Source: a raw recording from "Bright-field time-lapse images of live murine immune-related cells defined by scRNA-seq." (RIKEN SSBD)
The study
The depositors filmed single live mouse cells in bright field, isolated them with an automated cell picker and profiled each by single-cell RNA sequencing, which gave the cell its type. One set covers three cell lines (T cell, leukemia, hematopoietic progenitor); the other covers primary blood CD4+ T, CD8+ T and B cells.

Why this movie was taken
It is one of many recordings pairing a cell's bright-field appearance over time with its sequenced type. This cell was assigned to the leukemia line; the lines were apparently imaged as a mixture (inferred from the file name). Single panel, greyscale transmitted light, one focal plane, 20x objective. There is no reporter: brightness is optical contrast and depends on focus. 30 frames, 1 min apart, 0 to 29 min; no frames dropped or averaged. The field is a 32 x 32 µm crop, enlarged 4x to 0.08 µm per pixel (originally 0.32), so fine detail is limited. The crop appears re-centred on the cell in each frame (inferred), so travel cannot be read. No treatment, stimulus or control is recorded; medium, temperature and substrate are unknown.

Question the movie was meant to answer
No specific question is recorded; what, if anything, changes in the cell's outline, surface and internal contrast over 29 min?

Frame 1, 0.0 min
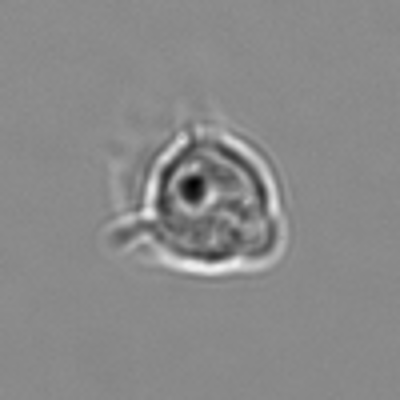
This is a single mouse leukemia cell, assigned to that line by its transcriptome. In such blood-derived cells, a thin actomyosin cortex under the plasma membrane sets the shape. Where actin polymerizes against the membrane, the cell extends sheets or spikes; where the cortex weakens or detaches, internal pressure pushes out a rounded bleb. With no stimulus recorded, the movie tests how much this surface and the interior remodel spontaneously over half an hour, with refractive differences as the only contrast.

The cell is about 11 µm across and already polarized in shape rather than resting as a sphere. It tapers to a blunt apex, bulges smoothly at one basal corner, and at the opposite corner extends a stubby process 3-4 µm long. The smooth bulge could be a bleb or a broad lobe; the process could be an actin-driven protrusion or a trailing tail, and one frame cannot decide. Faint, wispy contrast outside the apex and the process side is probably thin membrane sheets or ruffles, partly out of focus. The continuous, sharp border suggests an intact membrane. Inside, the cytoplasm is granular, and one compact body about 2 µm wide stands out, probably a vacuole, lipid droplet or ingested particle. The nucleus cannot be delimited with confidence.

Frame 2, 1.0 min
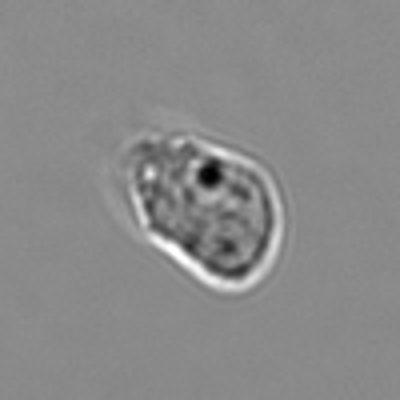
The cell remodels its whole cortex within a minute, replacing the three-cornered shape with an elongated one about 14-15 by 10 µm. The stubby process is gone and the basal bulge no longer stands apart, so both were short-lived. Retraction by actomyosin and absorption into the broader body are both possible, and the one-minute gap hides the steps.

The surface is now clearly asymmetric. One end is irregular and granular, with faint sheets beyond it on the side where wisps lay before, while the opposite end is smooth and evenly curved. The faint texture of the dish behind the cell shows that the cell also moved about 3 µm this minute, toward the irregular end. In migrating leukocytes, actin-driven ruffles mark the front, so the irregular end is probably the leading edge rather than a crumpled, contracting rear. A single step cannot exclude passive drift.

The compact body persists, now close to the membrane along one flank, which fits a discrete inclusion carried along as the cytoplasm rearranges. The sharp border elsewhere argues against lysis.

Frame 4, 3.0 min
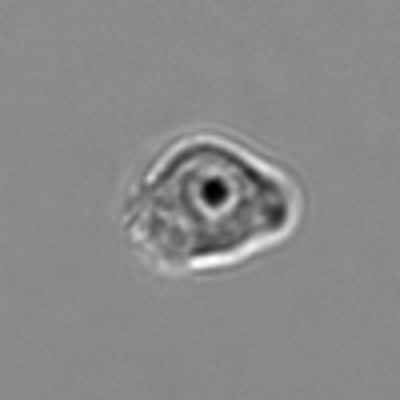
The cell keeps its polarity while rebuilding the irregular end twice in two minutes. At 2 min this end gathers into a knobby, granular projection about 3 µm wide, set off by a slight neck from a rounded body. By 3 min the knob is gone, and a broad, low-contrast margin with fine streaks occupies the same side, where faint sheets lay before. The weak edge contrast suggests thin, ruffled membrane, probably actin-driven, though defocus contributes. The knob may have been retracted or spread into this margin; a bleb is less likely, since blebs are usually smooth and clear at first.

The cell creeps only 1.5 and then 2.7 µm over these two minutes, but each time toward its irregular side, with the heading swinging as that side is rebuilt. This strengthens the reading of the irregular end as the front. The opposite end narrows from a rounded cap to a blunt nose, as a contracting actomyosin rear could.

The compact body shifts from the flank to near the cell's centre at similar size, so it is moved rather than dissolved; its sharper surrounding ring may be optical. The distinct border elsewhere and retained contents give no sign of lysis.

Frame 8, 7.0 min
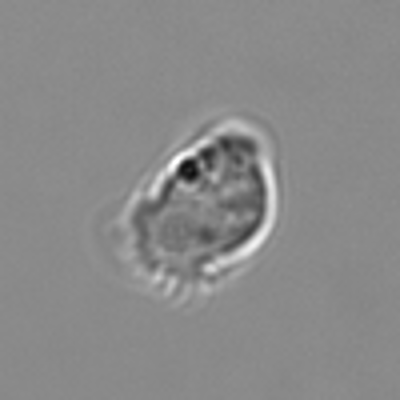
The cell accelerates from a creep into a run led by its irregular end, which is therefore its protrusive front. At 4 min this end is only a narrow, knobby tip and the cell moves under 2 µm in the minute. By 5 min the body behind it has a nearly straight edge, with a faint veil and a pointed spike beyond it. By 6 min a thin sheet reaches about 6 µm out, with granular cytoplasm in its base, and the cell travels 6-7 µm in that direction, its front edge outrunning its rear so that it stretches to about 18 µm. Arp2/3-branched actin probably drives such a lamella, with cytoplasm then flowing in.

At 6 min the trailing end pinches into a rounded knob, resembling a leukocyte uropod shaped by myosin II contraction; a bleb is possible.

By 7 min the cell has advanced another 6 µm. The knob has merged into a blunt nose, and a broad, scalloped margin with short ribs, probably folds or actin bundles, lies ahead of where the long sheet ended. The sheet was therefore probably filled by the advancing body rather than simply retracted. The long axis swings with the direction of travel, so the cell is turning. The compact body now sits against one flank, with smaller dark granules toward the nose.

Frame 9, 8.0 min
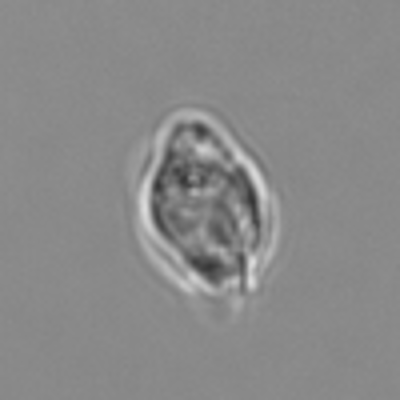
The cell makes its longest step so far, about 11 µm in the minute, while turning by roughly 70 degrees and gathering its broad, scalloped front into a narrower one. It lengthens into a spindle of about 14-15 by 10 µm that lies along the new direction of travel, so the wide margin lasted no longer than earlier protrusions. Of the several short ribs, one straight rib about 3 µm long now stands out at a corner of the tapered, leading end, with a faint veil just beyond it. The rib is probably a fold in the thin membrane sheet or an actin bundle stiffening it, and the veil suggests that some lamella persists there.

The trailing end draws out into a rounded nose with shallow indentations on both flanks, as mild myosin II constriction behind the cell body could produce. The swing of the axis matches the new path, which favours turning over passive rolling.

The compact dark body at the flank is gone from view; a small ring with a light centre lies deeper in the cell, still toward the rear. This is probably the same inclusion at another focal depth, since a small refractile body changes from a dark disc to a ring as it leaves focus, though its identity is uncertain. The continuous border still argues against lysis.

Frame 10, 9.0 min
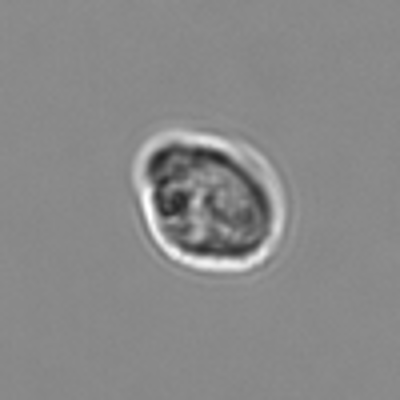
The cell ends its elongated phase within a minute by letting its rear catch up with its front. The straight rib and the veil beyond it are gone, and the spindle is now a smooth oval of about 12-13 by 10 µm. The cell has still moved almost 8 µm, its leading edge by about 6 µm and its trailing edge by about 9 µm, so the shortening comes mainly from rear retraction, probably by cortical myosin II tension, as front protrusion slows. The rim contrast is stronger around much of the border, which fits a rounder, thicker cell edge, though a focus change could do the same. The smaller outline therefore need not mean lost volume.

Polarity is not fully erased: the narrower end, with a shallow notch on its flank, lies toward the trailing side and is probably the former nose and its constriction. A thin, pale crescent along the opposite flank may be residual membrane sheet.

A dark, compact area about 2 µm wide lies beside the notched flank, probably the inclusion, though it looks less sharp than before and still partly out of focus. The smoother region beyond it could be the nucleus, but its boundary is unclear.

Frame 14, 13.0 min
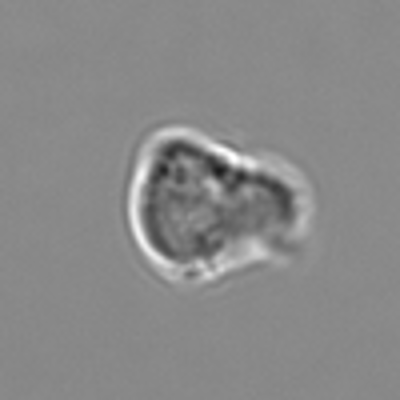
The cell breaks its compact pause and starts a new run, with the active front staying on the same side. At 10 min ruffled, streaky membrane reappears opposite the narrow end while the cell has moved under 3 µm; the membrane spreads to a granular veil at 11 min and a pointed sheet by 12 min, and travel toward that general side rises to about 7 µm per minute. By 13 min a broad lobe about 6 µm long, filled with grey cytoplasm, occupies the front. Branched actin probably extends the thin sheet first, and cytoplasm then flows in, pushed by rear contraction; this supports the filling suggested at 7 min.

Meanwhile the trailing end pinches into a rounded knob at 11 min, swells into a paler, smooth lobe at 12 min, and is absorbed by 13 min. Its place behind the moving cell fits a uropod being drawn forward, but a rear bleb refilling fits too.

The waist behind the new lobe may be a contractile ring or the nucleus lagging behind. In place of the dark inclusion, the rear half holds a bright spot at 10 min and a small ring with a pale centre at 11 min, probably the same refractile body out of focus. By 13 min several dark granules gather near the waist, and it can no longer be followed confidently.

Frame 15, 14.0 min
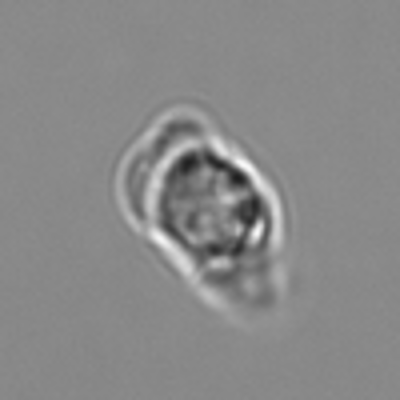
The cell probably blebs at its rear, the clearest such event so far. A smooth, pale, two-lobed cap 2-3 µm deep has appeared on the trailing side, where the border was a single smooth curve at 13 min, while the cell advanced about 6 µm the other way. A bright arc still separates the cap from the granular body. In blebbing cells, pressure from myosin II contraction lifts membrane off the cortex, fluid enters first, and the old cortex can remain briefly as an inner boundary. That arc fits such a remnant, but it could be only the edge of granular cytoplasm drawn forward faster than the rear membrane. The shallow notch between lobes suggests two neighbouring blebs or a tether. The pale rear lobe at 12 min may have been a similar bleb.

At the leading end, the broad, grey-filled lobe has given way to a tapering, faint, streaky margin, probably thin lamella. Granular contents now pack into a rounded core about 9 µm across, consistent with the main body moving up into the ground the lobe had taken. The axis lies along the direction of travel, which favours turning over rolling.

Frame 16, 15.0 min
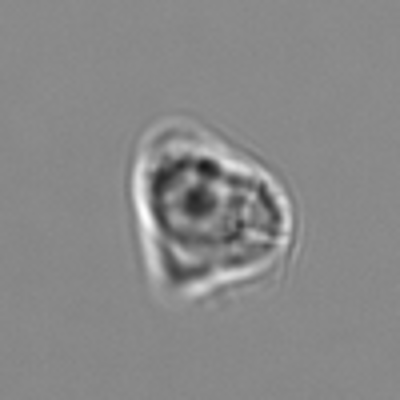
The cell keeps running, about 10 µm this minute, while probably retracting its rear blebs and drawing in the tapering front. Of the two pale lobes, one is gone and the other remains on the trailing side as a single low cap about 2 µm deep, its inner arc now diffuse. In other blebbing cells, a bleb expands for 10-30 s, an actin cortex re-forms inside it, and the cortex is pulled back over 1-2 min [PMC4632591], while the old inner cortex is degraded [PMC12699424]. This timing and fading fit that sequence, though rear membrane lagging behind the granular core could look similar.

The faint, streaky front margin is also gone. The cell is now three-cornered, about 12 by 14 µm, with one grey-filled pointed corner and a blunt corner carrying a straight rib, probably a membrane fold or actin bundle. The path of travel passes between these two corners, so either could lead next, and which descends from the old front is unclear.

Inside, a rounded domain 6-7 µm across surrounds a dark body of about 2.5 µm. This could be the nucleus with a prominent nucleolus, common in leukemia cells, but the body could equally be the earlier inclusion returning to focus.

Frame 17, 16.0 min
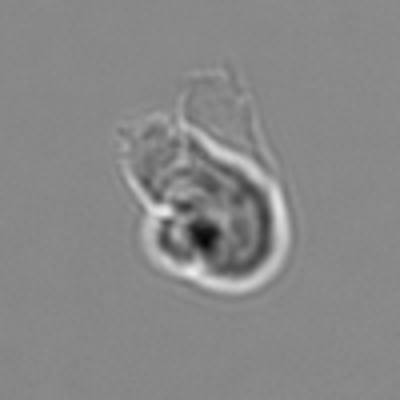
The cell travels nearly 12 µm within the minute and trails two thin sheets behind a smooth, rounded leading body about 11 µm across. One sheet is almost clear, 5-6 µm long, with a ragged edge, and lies over ground the cell occupied a minute earlier; its neighbour carries faint granular cytoplasm. Their place at the rear suggests membrane still stuck to the dish and stretched as the body pulled away, rather than a new leading edge. A lamella protruding backward, perhaps because the cell is about to change direction, remains possible, and some passive drag on a loosely held cell cannot be excluded. The straight lines along the margins are probably folds or taut edges.

Away from the sheets, two sharp clefts set off a smooth lobe 3-4 µm wide, as local myosin II constriction could; a bleb is possible. The low rear cap at 15 min lay on the side where the sheets now stand, so its slack membrane may have been drawn out into one of them.

The dark body, now angular, sits by the clefts in the leading half, and the rounded domain around it is no longer distinct. That modestly favours an inclusion over a nucleolus, though focus matters.

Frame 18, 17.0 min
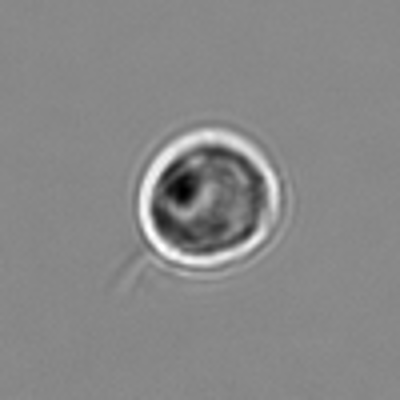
The cell brakes and rounds up within a minute. Its step falls from nearly 12 to about 5 µm, the trailing sheets and cleft-bounded lobe are gone, and the outline becomes a near-circle about 11 µm across, its roundest shape so far. The rear edge advanced about twice as far as the front, so the trailing membrane was probably drawn in by myosin II tension around the cortex while actin protrusion at the front stalled or adhesions were released. The strong, even rim fits a thick, rounded cell, though focus may add to it. Loss of the clefts means the constriction was transient, so the lobe was not a stable uropod.

One faint, straight strand about 3-4 µm long extends from one flank. It stands away from where the sheets were and reaches beyond the ground covered at 16 min, so it is not simply their remnant. A thin filopodium, a membrane fold, or a retraction fibre left by a brief extension between frames are all possible.

The dark body persists at similar size, now close to the membrane on the trailing side, beside a broader, smoother domain that could be the nucleus. That further favours an inclusion over a nucleolus. Its shift could reflect rolling or internal flow. The continuous border and retained contents suggest reversible rounding rather than lysis, but only renewed protrusion would confirm that.

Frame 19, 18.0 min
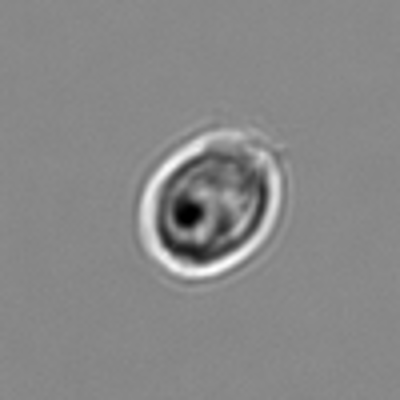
The cell comes nearly to a standstill, moving under 2 µm in the minute, and begins to break its rounded symmetry, probably starting a new protrusion on the side opposite the former strand. The near-circle has become an oval of about 12-13 by 10 µm. At one end the strong rim gives way to a shallow, pale grey cap 3-4 µm wide and about 1 µm deep, with a tiny irregular tip beside it. Local actin polymerization lifting a small ruffle fits the ragged edge, but the smooth, clear part could be a small bleb where the cortex has weakened. The small step is toward this cap and more than 90 degrees away from the earlier run, so the cell may be choosing a new front. Elsewhere the border stays smooth, as a cortex still under myosin II tension would keep it.

The straight strand is gone, so that fine process was drawn in or released, or has left focus.

The dark body is now rounder, about 2 µm wide, and lies slightly farther from the membrane. Its compact form again favours an inclusion, though its darker core may reflect focus. The renewed asymmetry supports reversible rounding, but so small a cap does not yet confirm it.

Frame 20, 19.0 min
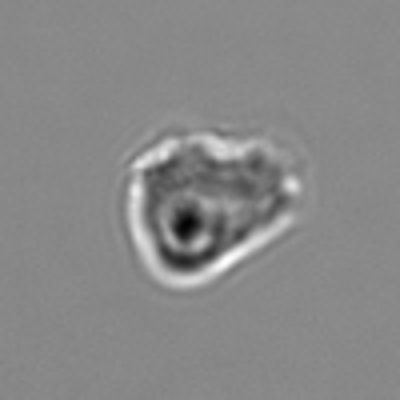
The cell resumes full protrusion, which confirms that the rounding at 17 min was reversible. The side that carried the small cap has opened into a broad, scalloped front about 13 µm across, filled with grey, granular cytoplasm, while the opposite end stays smooth and rounded. The uneven margin favours an actin-driven ruffle over the bleb considered at 18 min. Branched actin probably pushes it out at several points, with the indentations marking places where it lags or folds back.

The flanks have straightened between the wide front and narrow rear, giving a wedge. Cortical tension pulling between spread front corners and a contracted rear would produce this. A small, bright tip at one corner could be a membrane fold or tiny bleb.

The dark body keeps its size and its place near the rear, so spreading of the front, rather than rolling, probably explains most of this change. Its persistence through another reshaping continues to fit an inclusion.

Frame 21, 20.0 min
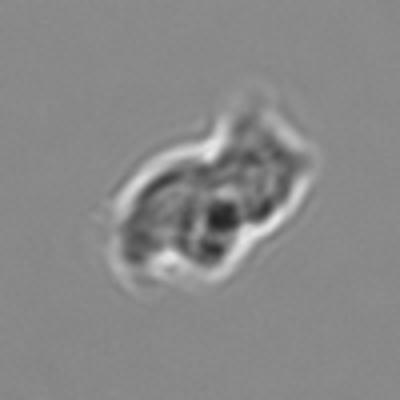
The cell abandons its broad front within a minute and concentrates protrusion into one lobe, elongating to roughly 17-18 µm, about as long as when it spread its large sheet at 6 min. It also breaks into a run again, covering about 9 µm toward the lobe, with the front edge advancing about 10 µm and the rear only about 6 µm; this difference produces the stretch. The lobe is about 7 µm wide and already filled with granular cytoplasm, while a faint, ragged margin reaches 2-3 µm beyond it. Branched actin probably drives that thin edge, with contents following behind, as at 13 min.

Notches on both flanks form a waist of about 7 µm between the lobe and the rounded remainder. Local myosin II contraction could squeeze cytoplasm forward there, though a front outrunning its rear would also leave a waist. Cytokinesis is unlikely after such rapid, reversible constrictions.

The trailing end is no longer smooth: a pale indentation and thin rim suggest a membrane fold or a small bleb. The dark body, near the rear at 19 min, now lies at the waist, consistent with forward flow. The smaller dark granule beside it may be a separate inclusion.

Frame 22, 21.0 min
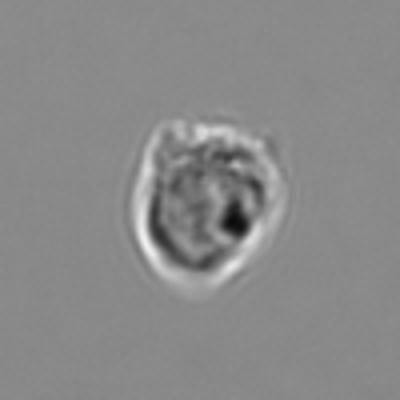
The cell collapses its elongated form within a minute without stopping: it advances another 9 µm and shortens to one compact body of about 12 by 13-14 µm. The trailing edge moved about 12 µm and the leading edge only about 7 µm, so the rounded remainder flowed forward into the lobe rather than the lobe being pulled back. Myosin II contraction at the rear probably drives this. The waist has disappeared without leaving two separate bodies, which further argues against cytokinesis.

The cell stays polarized. The trailing end tapers to a smooth, strongly outlined tip, as a tensed rear cortex would, while the leading margin is crumpled, with small bright knobs and a pointed corner. Since it faces the direction of travel, new ruffles are more likely there than folds left by retraction. A pale band along one flank may be a thin sheet.

The dark body now lies against that flank and looks teardrop-shaped. The smaller granule is no longer separate, so the two may overlap or touch; fusion cannot be shown.

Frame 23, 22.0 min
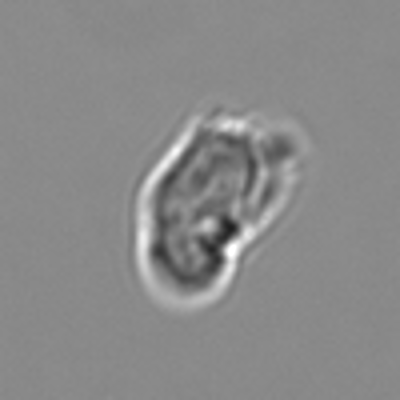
The cell re-extends within a minute, lengthening to about 15-16 µm and unfolding a sheet along one flank and the front corner. The sheet reaches 3-4 µm beyond the granular body, whose edge remains visible as an inner border, and carries a straight rib and a grey patch near its tip. Branched actin probably spreads it, with the patch either cytoplasm entering or a thickened fold. Because it emerges where the pale band lay at 21 min, that band was more likely an early sheet than a retraction remnant.

Where the sheet ends, a sharp notch indents the flank, and the tapered rear has become a rounded lobe 7-8 µm wide. Local myosin II constriction could produce both, although the notch is one-sided and may simply mark the junction between sheet and body.

The dark body stays beside this flank, which argues against much rolling. It now looks angular and partly divided, fitting two touching granules rather than a fused one, though focus or deformation at the notch could also explain it.

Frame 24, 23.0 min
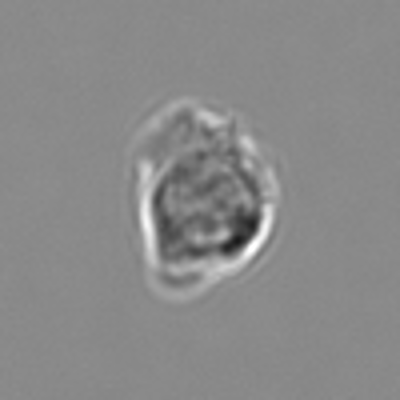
The cell runs about 8 µm within the minute and shifts its protrusion across the front, replacing the flank sheet with a pale margin about 4 µm deep over the opposite front corner. Only small knobs and a thin strip remain on the flank where the earlier sheet stood. Because the cell travelled obliquely toward that sheet, its body may have advanced into it while branched actin opened a new margin on the other corner; retraction of the sheet is the alternative.

Granular contents gather into a rounded core about 9 µm across, and the trailing lobe they occupied is reduced to a clear cap 2-2.5 µm deep behind a bright inner arc. As at 14 min, this fits a rear bleb with fluid beneath lifted membrane, but cytoplasm squeezed forward out of a collapsing rear would look much the same.

The flank notch is gone, so that constriction was transient. The dark material stays on this flank but stretches into a crescent of roughly 3-4 µm against the smooth cortex. Two or more adjacent granules fit better than one rigid body, although focus could blur them together.

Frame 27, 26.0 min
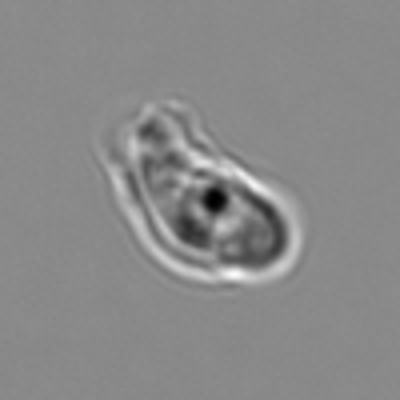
The cell pauses, opens a second protrusion beside the old front, and then turns by more than 100 degrees to follow it. At 24 min it is compact and moves under 3 µm, with its front sheet reduced and the clear rear cap replaced by granular cytoplasm, which favours a refilled bleb over the collapsing rear considered earlier. By 25 min it has barely moved, about 1 µm, yet a ragged, grey-filled lobe extends from a pointed flank corner, with a concave, strongly outlined edge between it and the old front. Branched actin probably drives both ends for a moment, and tension stretches the cortex between them.

By 26 min the cell is 17-18 µm long and has travelled about 7 µm toward the new lobe. The lobe has become smooth and rounded and now leads, while the old front has narrowed to a granular tip with faint membrane around it and trails. The new protrusion has therefore won, and the former front has probably become the rear. A double border along one flank, already visible at 24 and 25 min, suggests a thin sheet or fold.

The dark body is again one compact disc of about 2 µm from 24 min, and moves from flank to centre, so the crescent at 23 min was probably one inclusion blurred with neighbouring dark cytoplasm.

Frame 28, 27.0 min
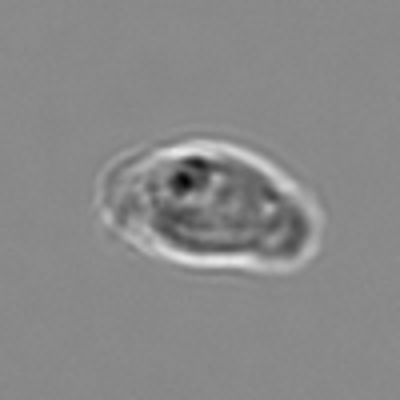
The cell runs along its new axis, covering about 9 µm toward the rounded lobe, so that end is now the front and the old front trails. It keeps its length, about 18 µm, because front and rear edges advance at nearly the same rate. The trailing tip, narrow and granular at 26 min, has widened into a pale, curved margin roughly 3 µm deep, with small granules behind it. As this end is being pulled along, slack rear membrane, a low bleb or a trailing sheet are more likely than a new leading edge. The leading end remains smooth and rounded with only a thin pale rim, so the cell can advance without a broad visible ruffle at this moment.

The concave flank now bulges outward and the double border is gone, so that sheet or fold was probably absorbed as cytoplasm redistributed. Slight indentations set off the leading lobe from the body. The axis has swung to match the path, as expected for turning.

The dark body shifts from the centre toward the rear and one flank. A separate dark patch lies between it and the cortex, which reopens the two-granule interpretation set aside at 26 min, though the patch could be dense cytoplasm.

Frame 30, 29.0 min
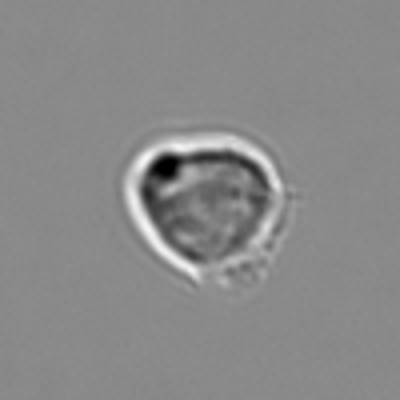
The cell makes its fastest step and then contracts from the rear while keeping a small ruffled front. From 27 to 28 min it advances about 13 µm at a length of some 18 µm, in the same direction as before, so its polarity is maintained. The leading lobe has lost its strong rim and opened into a ragged, low-contrast margin, as actin-driven ruffling would produce. The trailing end has become a smooth, clear cap about 2 µm deep outside a bright inner arc, with a notch on one flank. It stands where the pale trailing margin lay at 27 min and fits a rear bleb or a constricted, uropod-like rear.

By 29 min the cap is absorbed and the body shortens to about 12 µm. The trailing edge advances about 7 µm and the leading edge only about 2 µm, so the rear catches up with a slowing front, probably through myosin II contraction. Folded, granular membrane 2-3 µm deep remains on the leading side. The dark body, near the trailing end at 28 min and a single disc again at 29 min, sits against the smooth rear cortex. In dendritic cells lysosomes gather at the contracting rear [PMC8184920], but this body is unidentified.

The recording ends with the cell polarized and its border largely continuous: its protrusions last only minutes, while at least one inclusion probably persists.

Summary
The cell travels by repeated cycles of front extension and rear catch-up. The faint background texture shows a path of about 170 µm in 29 min, roughly 6 µm per minute, and a net displacement of about 84 µm. Branched actin probably pushes the front and myosin II tension pulls the rear; neither protein is labelled, so these mechanisms come from other leukocytes. Ruffled sheets or granular lobes usually lead. When the front outruns the rear, the cell stretches to about 17-18 µm (6, 20, 26-28 min); when the rear catches up, it compacts (9, 17, 21, 29 min). At 17-19 min it rounds up, nearly stops, then sets off in a new direction. At 24-25 min it pauses again, opens a second lobe and turns by more than 100 degrees to follow it. The sheets at 16 min trail the moving body. Clear caps at 14, 23 and 28 min lie at the rear and are probably blebs or constricted rears. A dark inclusion recurs throughout, while the largely continuous border gives no sign of lysis.

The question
The movie clearly shows that the outline and surface change, but answers only partly for internal contrast. The outline shifts between compact forms of about 11-14 µm (9, 17, 21, 29 min) and elongated forms up to about 18 µm (6, 20, 26-28 min). The surface alternates between smooth (9, 17 min) and ruffled or folded (6, 19, 21, 29 min). Inside, granular cytoplasm fills lobes at the front (13, 20 min), and a dark body about 2 µm wide changes position and, around 8-11 min, turns into a ring or bright spot as a refractile body does out of focus. Re-centring hides travel at first sight, but the background restores it; one-minute gaps still hide intermediate steps. Of three other cells from this line, none travelled: one stayed round and in place, one changed shape slowly, and one changed shape with little net movement. This motile behaviour is therefore not shared by every cell of the line.

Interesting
1. Rounding or compaction with slowing precedes new directions: near 9-10, 17-19 and 24-25 min the cell takes steps of under 3 µm, then runs along a new heading. The cell may need to dissolve one front before stabilizing another, as an excitable actin-myosin cortex could. Confidence is good that it slows and turns, low on mechanism. Two cells of other lines drifted steadily one way, so medium flow may add to the longest steps, but runs in opposing directions, usually led by ruffles or lobes, argue against drift alone. Actin and myosin reporters imaged every few seconds, with Arp2/3 or ROCK inhibition, would test it.

2. A dark body of about 2 µm probably persists and lies behind the cell's centre, relative to its last step, in most minutes where it can be found (20 of 26). It could be a lipid droplet, lysosome or ingested particle; a nucleolus seems less likely. Lysosomes gather at the rear of migrating dendritic cells [PMC8184920]. Confidence in persistence is moderate, in identity low. Two other cells of the line also hold a small dark body at the cortex. Lipid, lysosome and DNA dyes with z-stacks would test this.

3. Clear caps with inner arcs sit at the trailing end (14, 23, 28 min) while ruffles usually occupy the front. The cell may bleb where its rear contracts and protrude by actin where it advances. Confidence is low to moderate, because granular cytoplasm pulled forward from the rear membrane would look similar. Membrane and actin reporters in 3D would separate these possibilities.

